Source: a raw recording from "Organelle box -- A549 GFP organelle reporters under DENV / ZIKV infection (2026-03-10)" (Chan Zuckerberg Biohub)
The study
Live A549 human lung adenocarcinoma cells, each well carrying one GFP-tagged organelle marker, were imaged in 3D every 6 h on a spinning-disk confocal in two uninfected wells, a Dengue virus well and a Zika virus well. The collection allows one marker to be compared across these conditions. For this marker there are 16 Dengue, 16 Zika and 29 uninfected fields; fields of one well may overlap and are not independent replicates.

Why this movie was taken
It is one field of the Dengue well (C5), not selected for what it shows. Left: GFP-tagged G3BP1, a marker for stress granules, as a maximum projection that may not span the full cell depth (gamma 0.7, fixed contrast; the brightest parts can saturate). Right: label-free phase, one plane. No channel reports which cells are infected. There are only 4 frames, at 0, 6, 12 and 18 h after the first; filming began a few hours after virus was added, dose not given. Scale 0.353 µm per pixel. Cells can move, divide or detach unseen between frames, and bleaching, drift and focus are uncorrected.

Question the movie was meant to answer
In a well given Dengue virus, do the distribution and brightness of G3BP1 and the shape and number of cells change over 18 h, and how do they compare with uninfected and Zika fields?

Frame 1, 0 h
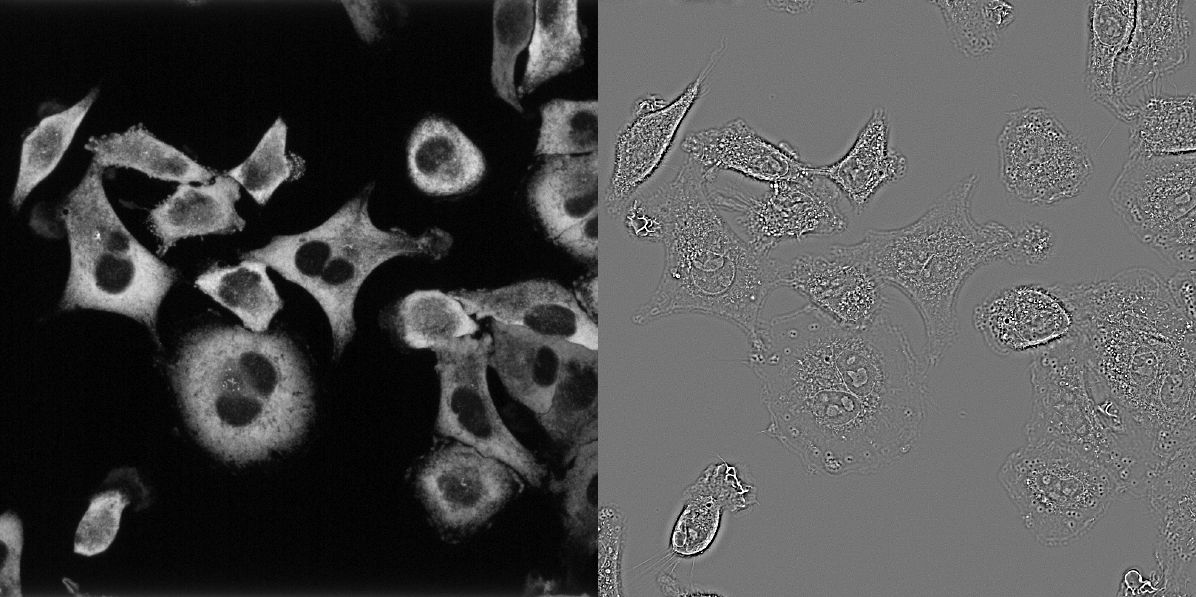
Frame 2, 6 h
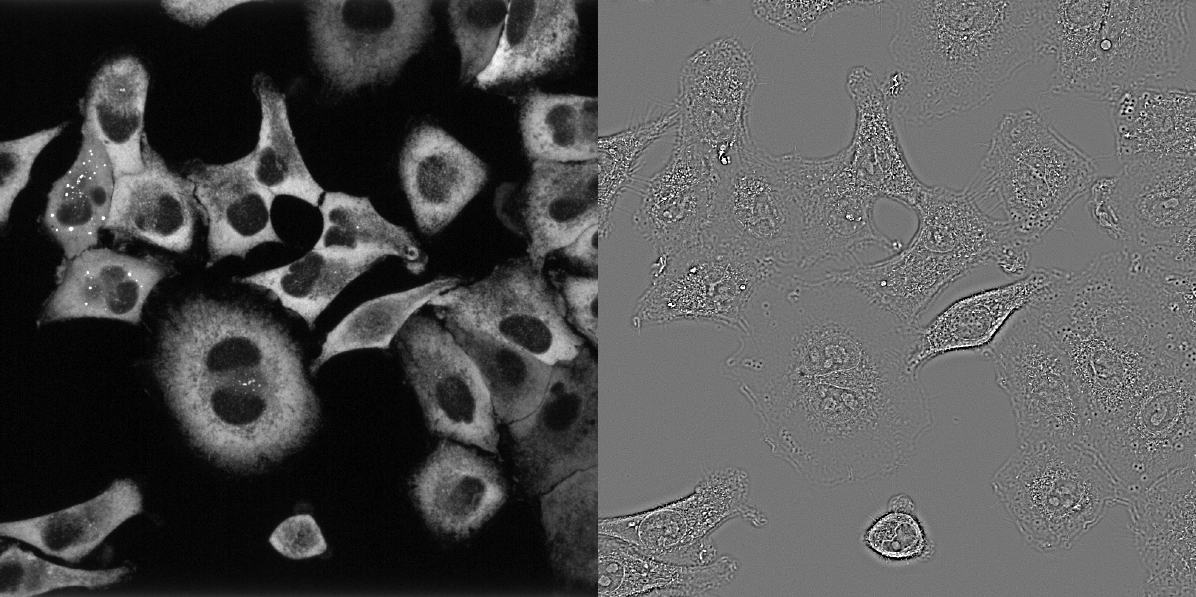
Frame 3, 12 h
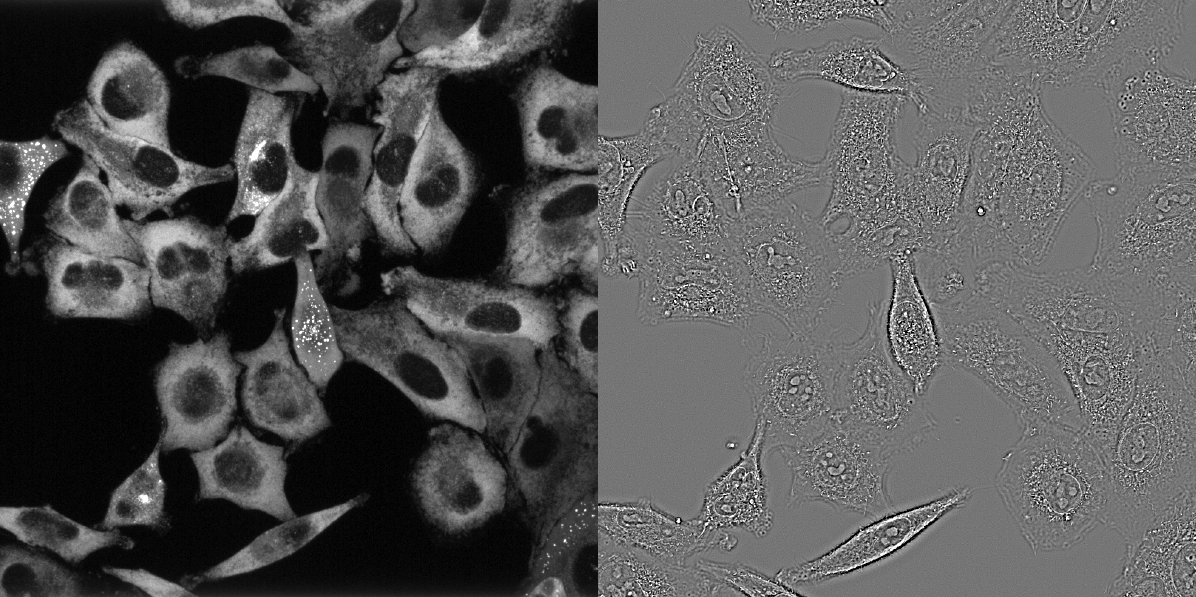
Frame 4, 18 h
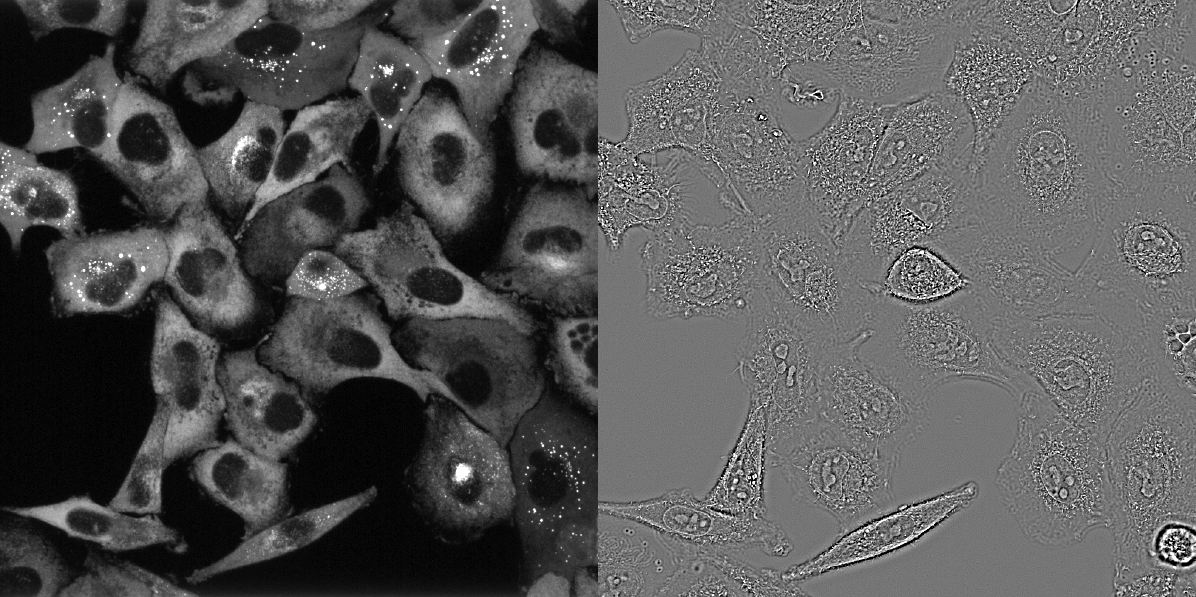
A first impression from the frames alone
A stationary, trackable cell builds a dense perinuclear G3BP1 mass within 6 h, with no scattered-foci stage seen. Frames: this cell keeps its place and rounded outline throughout, so its identity is more secure than most. It is essentially diffuse, with at most a faint central speck, through 12 h. At 18 h it has one compact, very bright mass with fine puncta around it. Other responders show many separate round foci of about 1 µm. Inference: this may be a second route of G3BP1 redistribution, such as recruitment to a viral replication compartment, an aggresome at the microtubule-organising centre, or autophagic or lysosomal GFP. Rapid fusion of granules between frames is also possible.

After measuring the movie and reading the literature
Stress-granule protein gathers at nucleus in virus wells
One trackable cell in a dengue well gained a single grainy patch of the stress-granule protein G3BP1 at its nucleus between two pictures six hours apart; similar patches were seen in all four virus-well fields viewed and neither of two uninfected fields, but how they form is not settled.

The deciding tests are missing: nothing here marks virus, RNA, membranes or the centrosome, frames are 6 h apart, and no count was blinded. The mechanism is therefore untested.

What is seen: G3BP1 is normally spread through the cytoplasm. In this dengue-well field one spread, nearly stationary cell is diffuse at 0, 6 and 12 h, apart from a small speck at 0 h, and has one dense G3BP1 mass at 18 h. It measures 7.3 × 5.8 µm and is 54% saturated. The ring around it dimmed by 36% while the total in a 38-px circle fell 11%, which fits existing protein moving into the mass, though focus, depth and bleaching are uncontrolled. Strong puncta numbered 4, 1, 0 and 19 across frames. In phase the mass lies within the nuclear outline.

Could the projection have made it? Overlapping granules at different depths, or a mass outside the projected depth at 12 h, cannot be excluded. Maximum projection does not sum depth, so thickness alone is an unlikely cause.

Masses of this kind appear in 4 of 4 virus-well movies viewed (three dengue, one Zika; about 13 cells at 18 h by eye) and 0 of 2 uninfected movies. These come from one well per virus. Automatic detectors did not separate conditions: uninfected frames gave 2-12 hits, virus frames 4-15, mostly bright rims.

Is it a second route? Of five mass-bearing cells traced back by eye, four had no scattered round granules at 12 h: the target and one each in DENV_1, ZIKV_1 and DENV_13, with a smooth or speckled zone beside the nucleus. The fifth, in DENV_1, stands where a scattered-granule cell stood at 12 h, so granules may have become a mass there. Some Zika cells hold granules and a central cluster together. Against merging, some granule cells kept scattered granules for 6 h. I put a separate route at about 45% and merging at about 35% for the target.

The nearest known result opened is PMC6613768: in fixed Zika-infected Huh7 cells G3BP1 strongly colocalises with double-stranded RNA. An arterivirus also draws G3BP1 to the perinuclear dsRNA region (PMC12282152); SARS-CoV-2 replication organelles instead exclude it (PMC10830107). What remains new is only a live before/after in a dengue-well cell. The record has no paper. The observation is confirmed; the 'second route' is partly supported. Deciding test: imaging every 10 min, then dsRNA/NS3 and eIF3 staining of the same cells.

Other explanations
Percentages concern how the target mass arose or what it is; they overlap.
1. Granules merge into the mass between frames: about 35%. For: the possible granule-to-mass cell in DENV_1, mixed cells in ZIKV_1, fine puncta around the target mass. Against: some tracked granule cells did not collapse within 6 h; 4 traced cells had no scattered round granules at 12 h. Not excluded for the target.
2. Aggresome or centrosome-linked aggregate: about 20%. For: one compact body at the nucleus; uninfected cells have a small bright speck near there, as has the target at 0 h. Against: some masses are crescents or loose grain fields. No marker.
3. Autophagic or lysosomal GFP: about 10%. For: grainy texture. Against: no clear vesicles at the site in phase; GFP is dimmed in acid (general knowledge).
4. Depth artefact: about 10%. The projection may not span the cell, so a mass could already have existed outside it at 12 h, or granules at different depths could overlie one another. Maximum projection does not add brightness through depth, so thickness alone would not make so bright a spot; the simultaneous 36% fall nearby fits redistribution, but a focus or depth change could also contribute.
5. Dying cell: under 5%. The cell stays spread with a visible nucleus.
6. Well effect unrelated to virus: about 10%. One well per virus, two control fields.

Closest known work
Nearest: PMC6613768 (opened in passages): fixed Huh7, Zika, one day. Same: diffuse G3BP1 in mock cells; in infected cells strong colocalisation with dsRNA, and colocalisation with E protein. Differs: no live timing, no dengue, different cell line. Left as new: only a live 6-h before/after of such a mass in a dengue-well A549 cell, with the identity of the mass untested.
PMC10830107 (opened in passages): A549; G3BP1 condenses West Nile, Zika and SARS-CoV-2 RNA; wild-type A549 make RNase L-dependent bodies in response to dsRNA. No perinuclear G3BP1 mass in passages read; G3BP1 was excluded from the SARS-CoV-2 replication organelle, which cautions against assuming replication-site recruitment.
PMC12282152 (opened in passages): an arterivirus redistributes G3BP1 to the perinuclear dsRNA region, asymmetric by 12 h, though G3BP1 and dsRNA are mostly in separate foci. Different virus family.
PMC7307175 (opened in passages): RNase L-driven antiviral stress granules; GFP-G3BP1 expression alone can induce granules.
PMC8857493 (abstract opening only): flavivirus uses VCP-NPL4 to disassemble stress granules.
TIA-1 recruitment to perinuclear tick-borne encephalitis sites is cited within PMC6613768; not opened.

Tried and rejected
Automatic mass counting failed. Three detectors found the target (5.5 times its surroundings, the highest ratio there) but also bright rims and granule cells in every condition. In a check the uninfected fields gave 2-12 hits per frame, overlapping the virus fields (4-15), so no automated count separates the conditions; the thumbnails and full fields show no grainy mass among the uninfected hits, by eye. A final detector returned no output, so the planned comparison of the mass site at 12 h with the nucleus was not obtained.

Against the separate-route reading: the possible granule-to-mass cell in DENV_1 and mixed Zika cells. Against a special precursor in the target: its grey veil over the nucleus at 6-12 h also occurs in uninfected cells. The target is not unique: another main-movie cell has a perinuclear mass at 12 h and, probably the same cell, at 18 h. Rejected: 'rounded, isolated cell'. Four listed movies were not opened.

